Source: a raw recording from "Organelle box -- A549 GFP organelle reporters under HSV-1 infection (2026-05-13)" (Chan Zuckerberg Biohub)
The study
Live human lung adenocarcinoma cells (A549), each well carrying one GFP-tagged organelle marker, were left uninfected or given mCherry-tagged herpes simplex virus 1 (HSV-1) at MOI 3 and imaged every 3 h on a spinning-disk confocal.

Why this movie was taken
It is one of 16 fields of infected well B3 with the LAMP1 marker; nine uninfected fields come from well A3. The collection pairs organelle reporters with phase, nuclear and virus signals; nobody chose this field for what it shows. Top left: GFP-LAMP1 (lysosome marker), a maximum projection that may not span the whole cell depth. Top right: label-free phase, one plane. Bottom left: virus mCherry, which fills infected cells, one plane. Bottom right: Hoechst (DNA), one plane. Eight frames, at 0, 3, 6, 9, 12, 15, 18 and 21 h after virus was added; 0.352 µm per pixel. Fluorescence has gamma 0.7, fixed contrast, and can saturate. Bleaching, drift and focus are uncorrected. Cells can move, divide or detach unseen between frames, and fields of one well may overlap.

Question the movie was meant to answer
Do the LAMP1 signal, cell shape and layer, nuclei and viral mCherry change over 21 h after virus is added, and if so when and in which cells?

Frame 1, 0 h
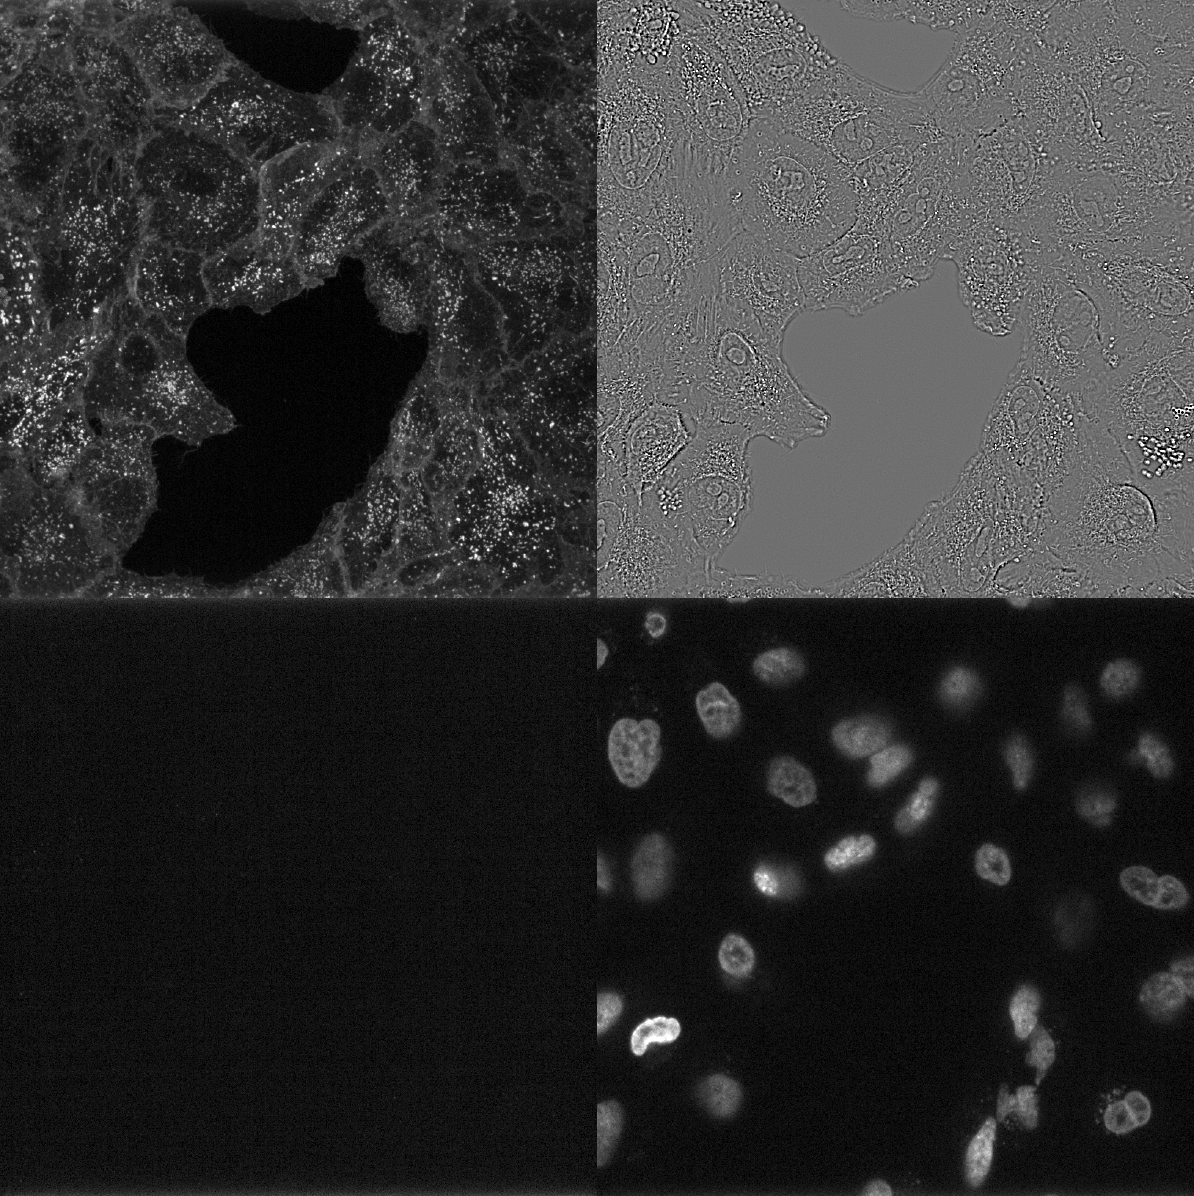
These A549 cells form a flat epithelial sheet whose GFP-LAMP1 marks late endosomes and lysosomes, the acidic compartments that degrade material from endocytosis and autophagy. HSV-1 has just been added. From other work, its capsids travel along microtubules to the nucleus, where viral genes are expressed in sequence and DNA is replicated and packaged; new virions then acquire envelopes from cytoplasmic membranes and leave. Here mCherry should report when each cell begins strong viral expression, against which lysosomes, nuclei and adhesion can be compared.

At this point the cells show no detectable infection: mCherry is at background everywhere, as expected before viral genes are expressed, though this cannot tell us which cells have taken up virus. LAMP1 sits in many separate puncta, often gathered around nuclei, with fainter signal tracing cell borders, probably the surface pool of the tagged protein. Lysosomal load varies, with large, bright compartments in cells along one side of the field. The cells are spread and mostly in contact around two bare gaps, and phase shows nucleoli. Most nuclei are oval with textured chromatin, but some are lobed or paired, and one compact, curved, very bright nucleus and one small ring-shaped one suggest a few stressed or dying cells already, too early to blame on the virus.

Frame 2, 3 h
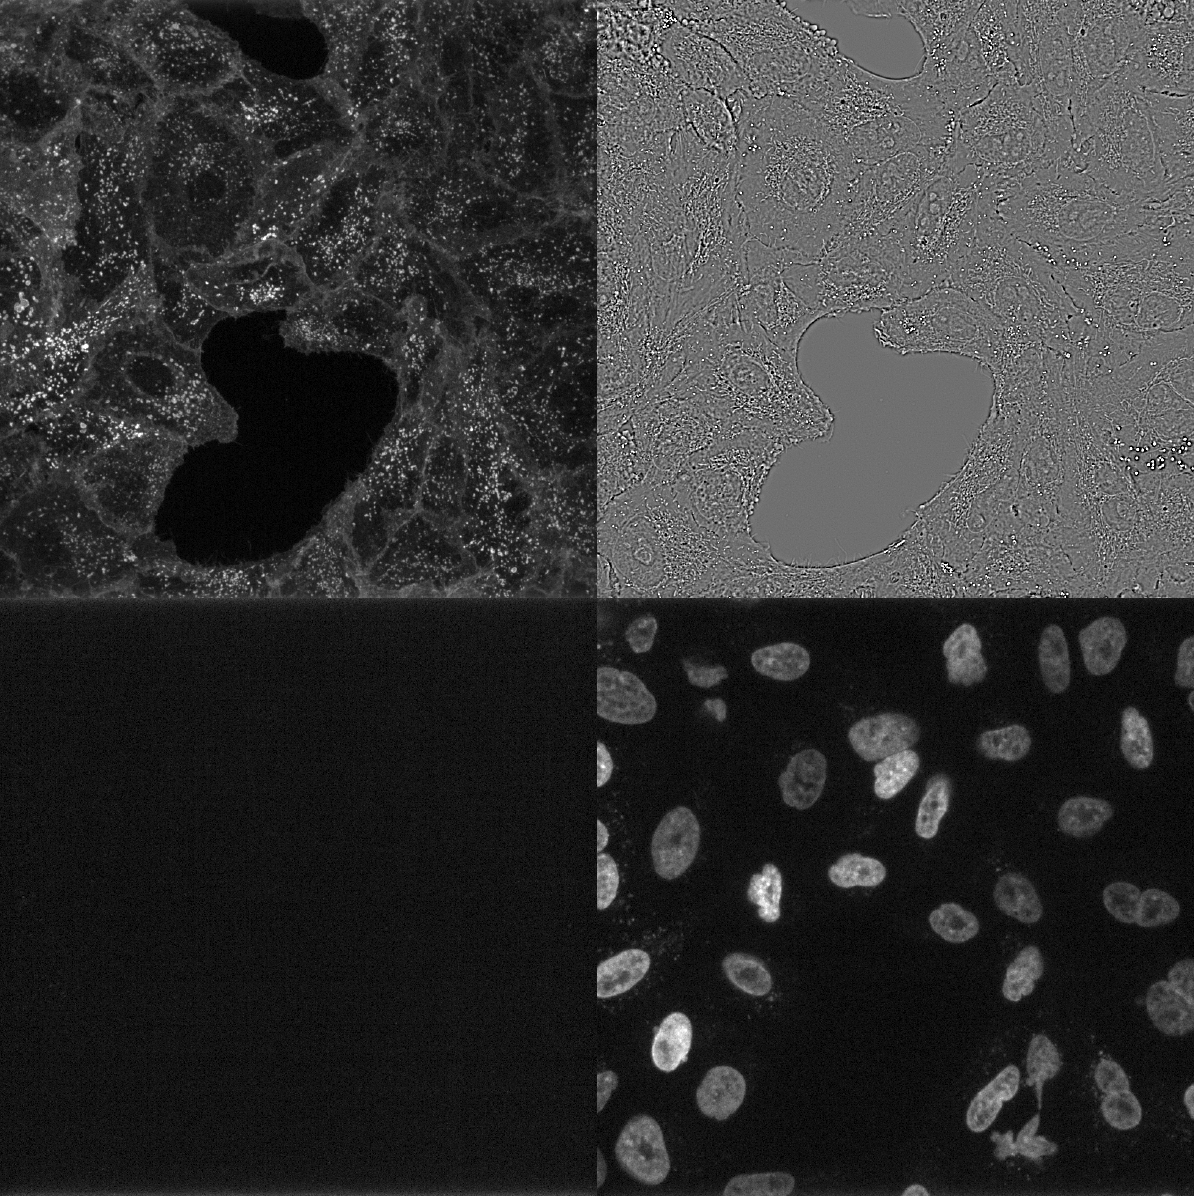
The sheet still behaves like a healthy, motile epithelium, and no cell yet shows detectable viral expression: mCherry remains at background. Virus may already have entered, and immediate-early genes may be active, but the reporter cannot show that.

Cells around both bare gaps have advanced, shrinking the larger one from about 6,400 to 4,300 µm². One cell on the upper margin of the larger gap has stretched along the edge and carried its nucleus with it, so adhesion and crawling, probably driven by actin protrusion, are intact. LAMP1 compartments remain abundant and punctate, and the coarse, bright ones in cells along one side keep much the same number and size, so lysosomal load there has not visibly changed. Nuclei look sharper largely because more lie in the focal plane, so their clearer texture is not evidence of viral replication compartments.

The bright curved nucleus I suspected was dying appears to have become a smooth oval, and the ring-shaped one probably a larger irregular nucleus, which weakens that reading. Across the larger gap, a thin DNA thread joins a tailed nucleus to its lobed neighbour, probably a chromatin bridge left by a faulty division before the virus was added.

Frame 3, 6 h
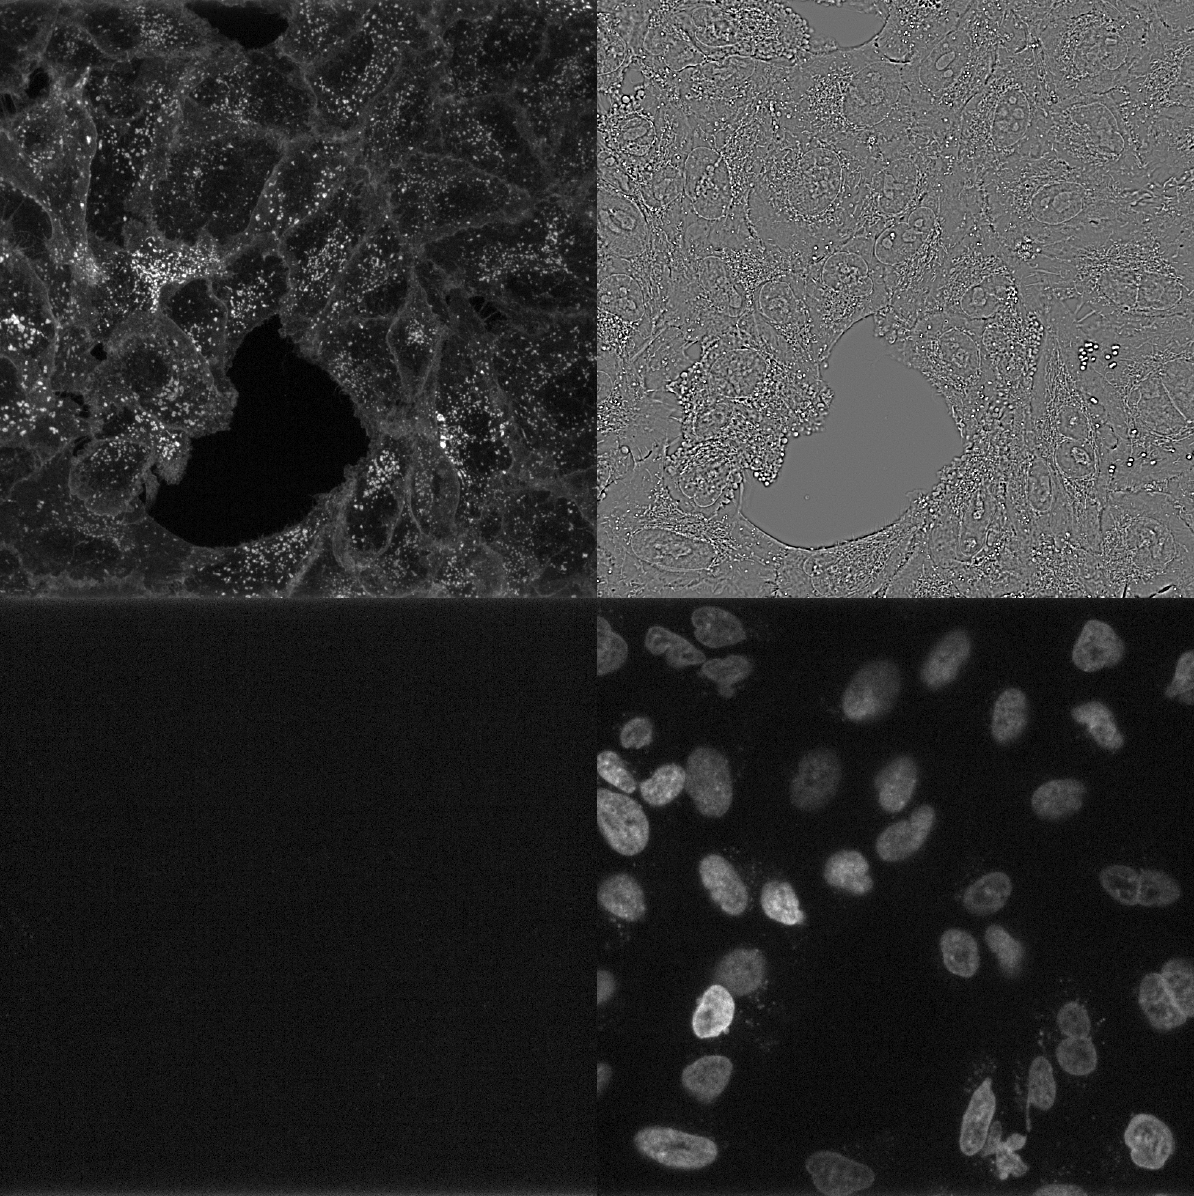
Some cells are beginning to lose their flat, continuous spread, although mCherry is still at background and none can yet be called infected. Beside the larger gap, one group has become thicker, granular and ragged-edged in phase, and small new openings, some crossed by fine strands, separate cells that were in contact. The strands are probably retraction fibres left as edges pull back. HSV-1 is known to round cells and loosen them from their neighbours, but crowding or ordinary migration could also do this this early. Elsewhere the sheet still advances, narrowing both gaps.

LAMP1 compartments have gathered into denser clusters in several cells, including the contracting ones, probably through inward microtubule transport or simple crowding as cells thicken; neighbours keep scattered puncta. Nuclei look smoother partly because many are out of focus, so this is not evidence of chromatin remodelling. The lobed nucleus and its thin-tailed neighbour persist unchanged in kind, which fits an old mitotic error rather than rapid death.

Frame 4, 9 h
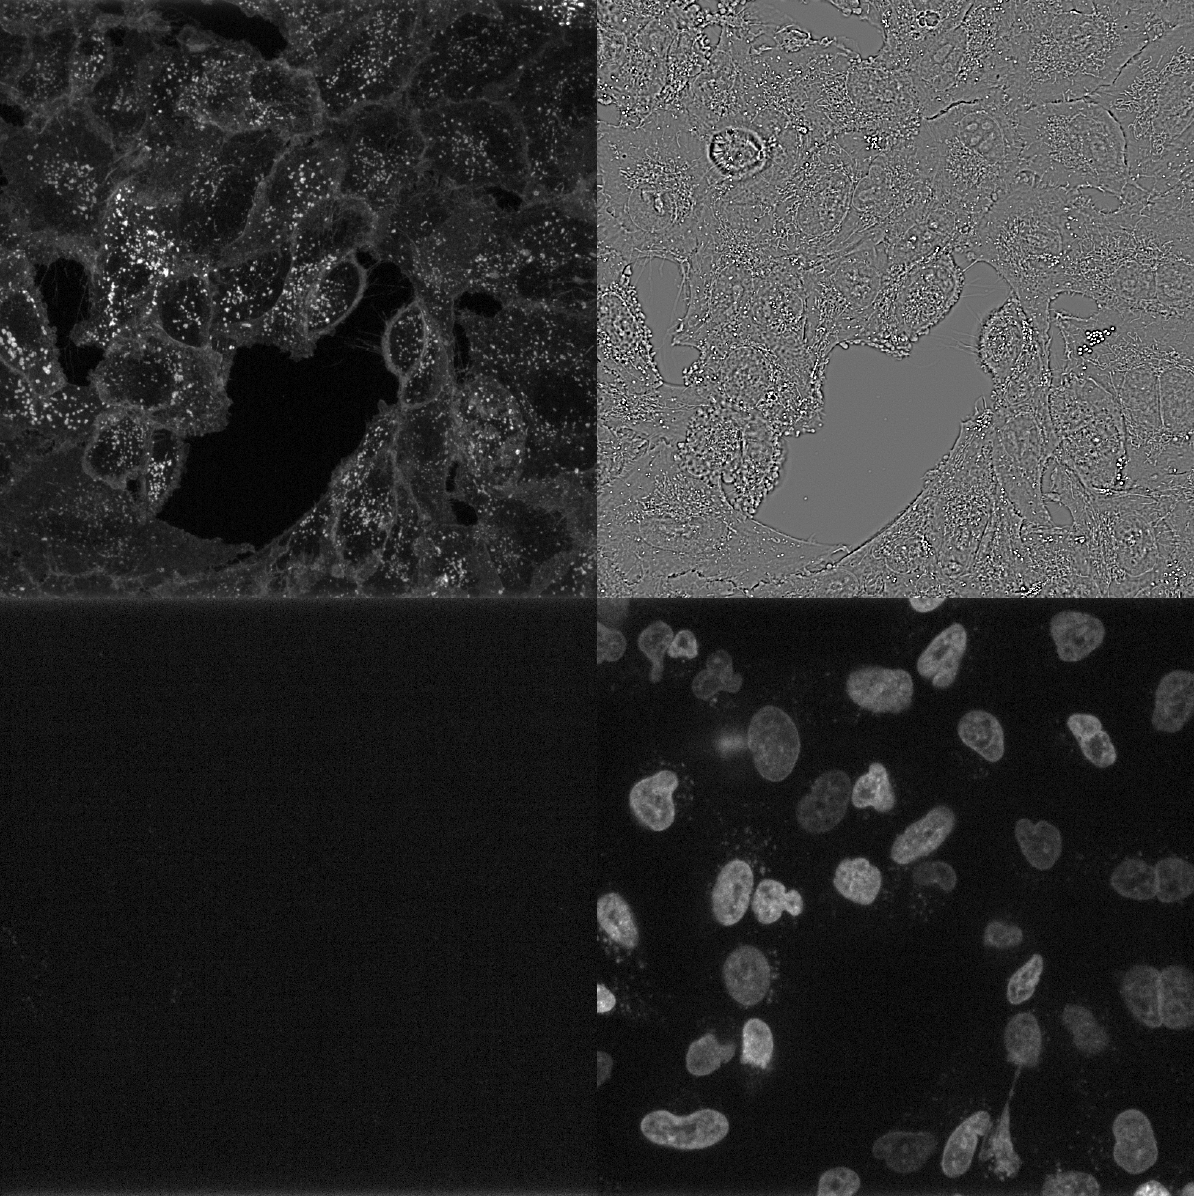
The sheet is now losing continuity faster than crawling can close it, undoing about a third of the earlier gap closure: bare area rises from about 8% to 11% of the field. The larger gap has opened between two cells that have drawn into compact, LAMP1-outlined bodies, with fine fibres still spanning the space; a new hole has appeared along one side, and smaller ones dot the sheet. Cells on the opposite margin still advance, so adhesion is failing locally. HSV-1 effects on actin and junctions could explain this, but so could ordinary contraction and migration; mCherry shows no cell-filling signal. Its barely visible specks, many near bright lysosomes, are probably autofluorescence or bleed-through, since a few such specks also occur in uninfected cells.

One cell has rounded up, with a blurred DNA bar out of focus: mitosis or early detachment. Several nuclei are more lobed or budded, probably deformed as cells contract. LAMP1 compartments remain punctate and unevenly loaded, with no general loss of puncta-bearing cells. The DNA thread still stretches between the tailed nucleus and its lobed neighbour, so the bridge holds as these cells move.

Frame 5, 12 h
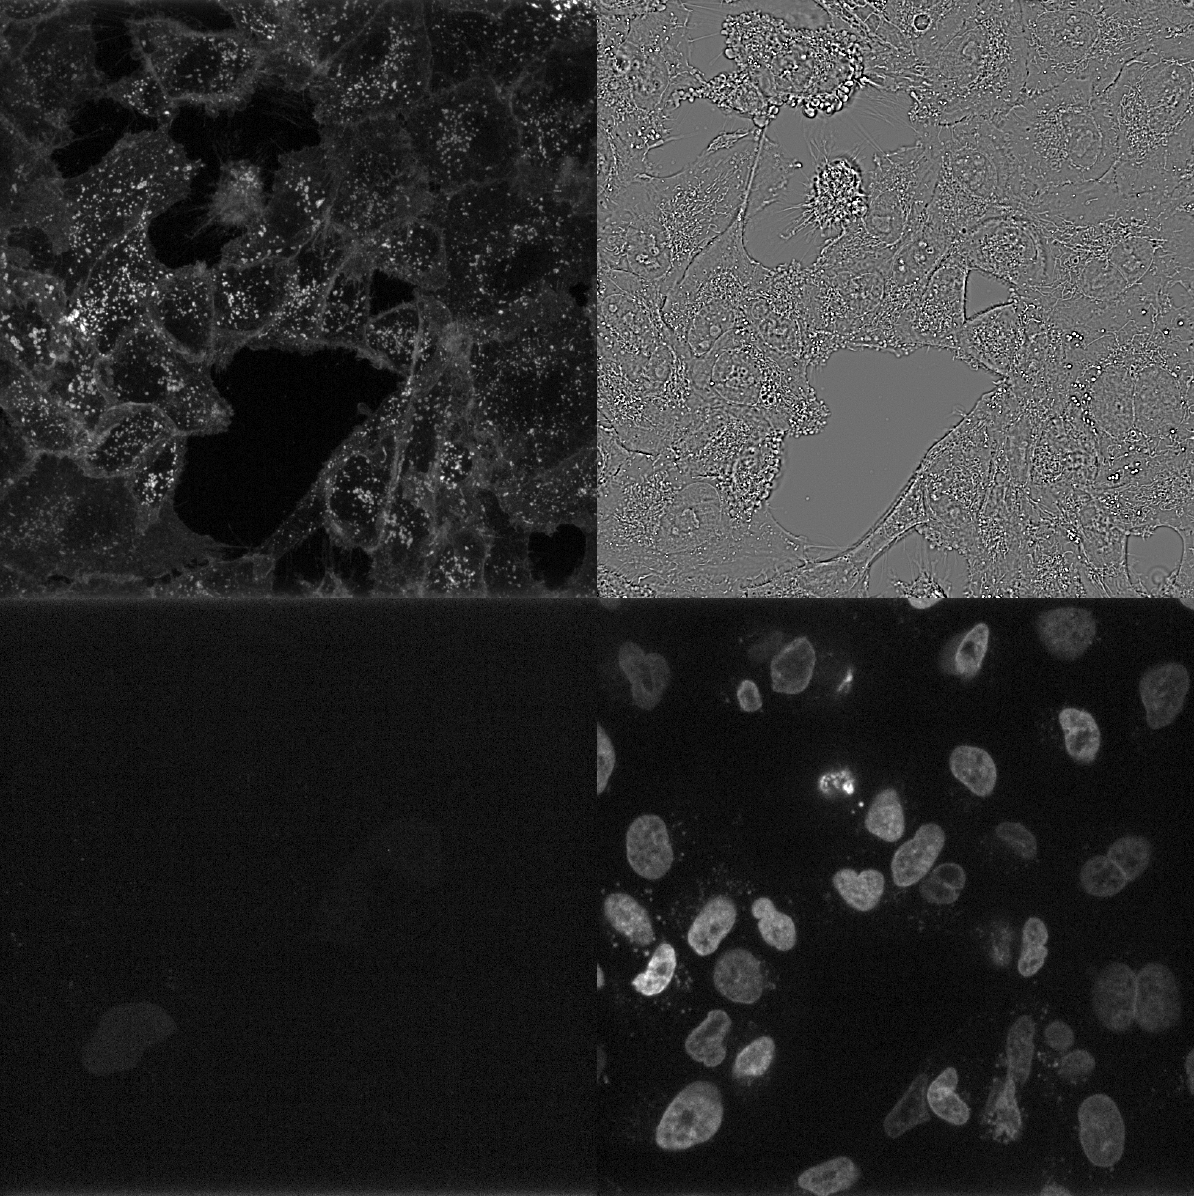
Viral expression has now become detectable in three cells. One, beside the larger gap, is dimly filled with mCherry; two touching cells to the right of the gap's upper end are about a third as bright and barely above background. The brighter cell belongs to the group that was thick and granular at 6 h, and one of the fainter pair probably matches a compact, LAMP1-outlined cell seen at the gap at 9 h, so contraction probably preceded the visible reporter in both. LAMP1 outlines the brightest cell and marks many puncta, so its lysosomes persist. Its nucleus is indented, and one of the fainter pair has a two-lobed nucleus with dark interiors and brighter rims, as HSV-1 replication compartments can produce, though nucleoli, folds or focus could too.

The damage extends beyond reporter-positive cells. Large openings now cut through the sheet's upper part, where cells have contracted into blebbed clumps. One rounded cell there, anchored by retraction fibres, holds bright, clumped DNA; with a detached DNA speck nearby, death seems likelier than mitosis. These cells lack visible mCherry, so early infection or virus-independent stress remains possible. Meanwhile neighbours have narrowed the larger gap, so crawling persists.

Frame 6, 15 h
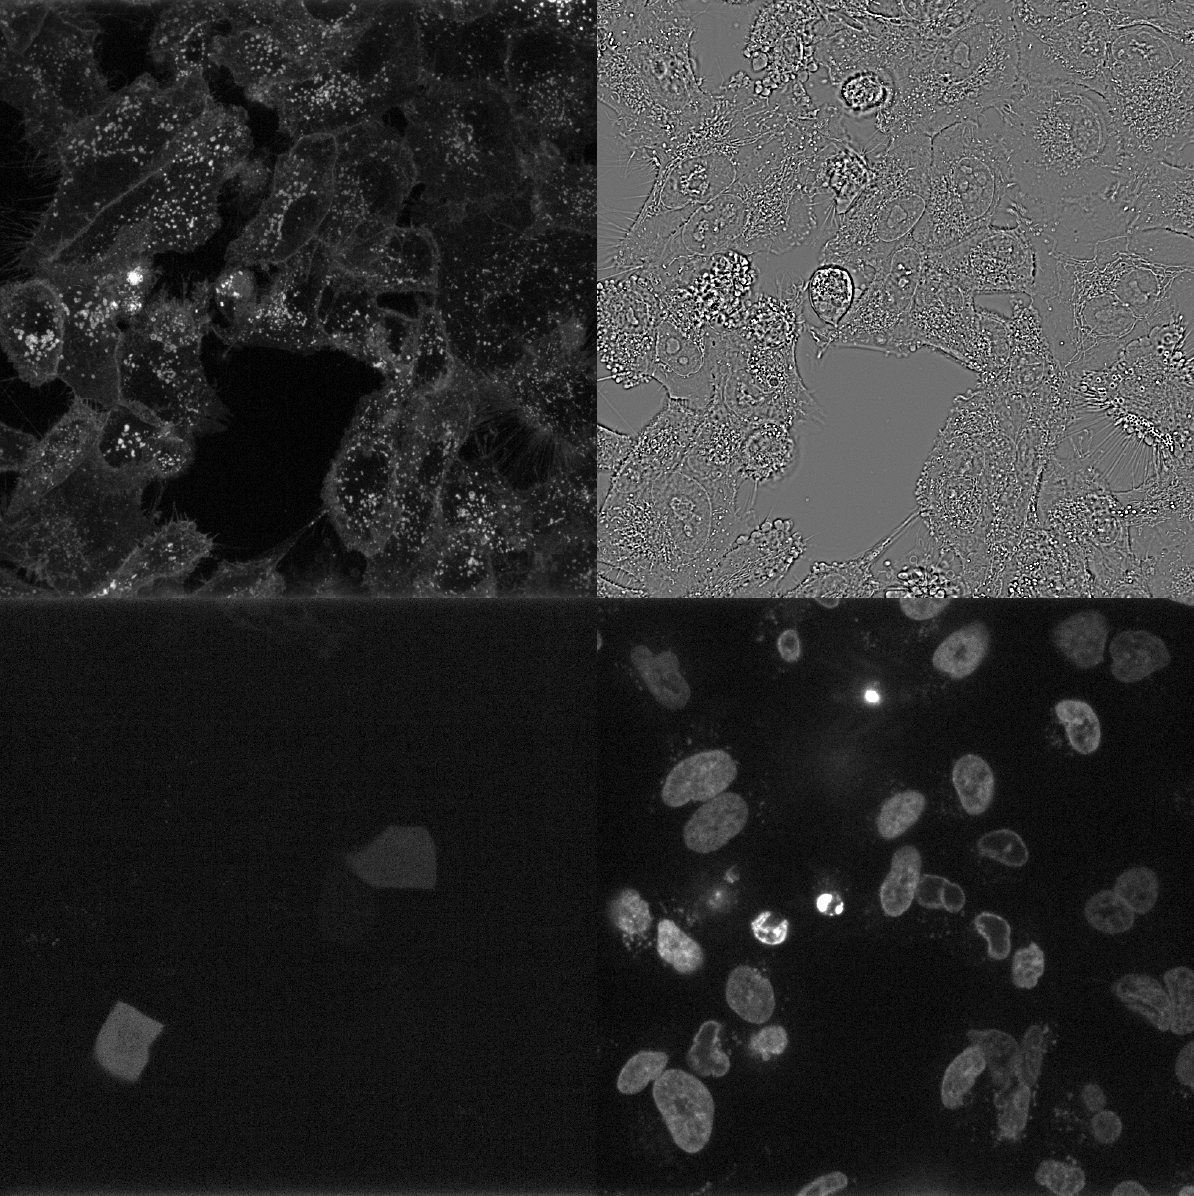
Viral expression is strengthening, and nuclear remodelling now accompanies it. The cell beside the larger gap and the right-hand cell fill six to eight times more brightly with mCherry than at 12 h, while the right-hand cell's neighbour has gained only slightly. New faint signal also appears in cells at the upper edge. The three established positive cells have hollowed nuclei, one bilobed or paired, with Hoechst confined mainly to a rim. Expanding HSV-1 replication compartments are known to push host chromatin outward [PMC6832731], so this match makes nucleoli, folds or focus less likely explanations. A similarly hollow nucleus nearby lies in a cell whose mCherry is only marginally above background, so it is probably infected too, with nuclear change ahead of a clear reporter.

These reporter-positive cells remain attached. In the brightest, LAMP1 compartments form a coarse cluster, probably redistributed rather than lost.

Death is advancing separately: several rounded or blebbed, mCherry-negative cells contain condensed or fragmented DNA, suggesting apoptosis. Early infection, abortive infection or unrelated stress could be responsible. Elsewhere, spreading cells have largely refilled the upper openings, while new gaps expose retraction fibres at the left margin. Bare area stays near 14% of the field, so crawling and detachment are in balance.

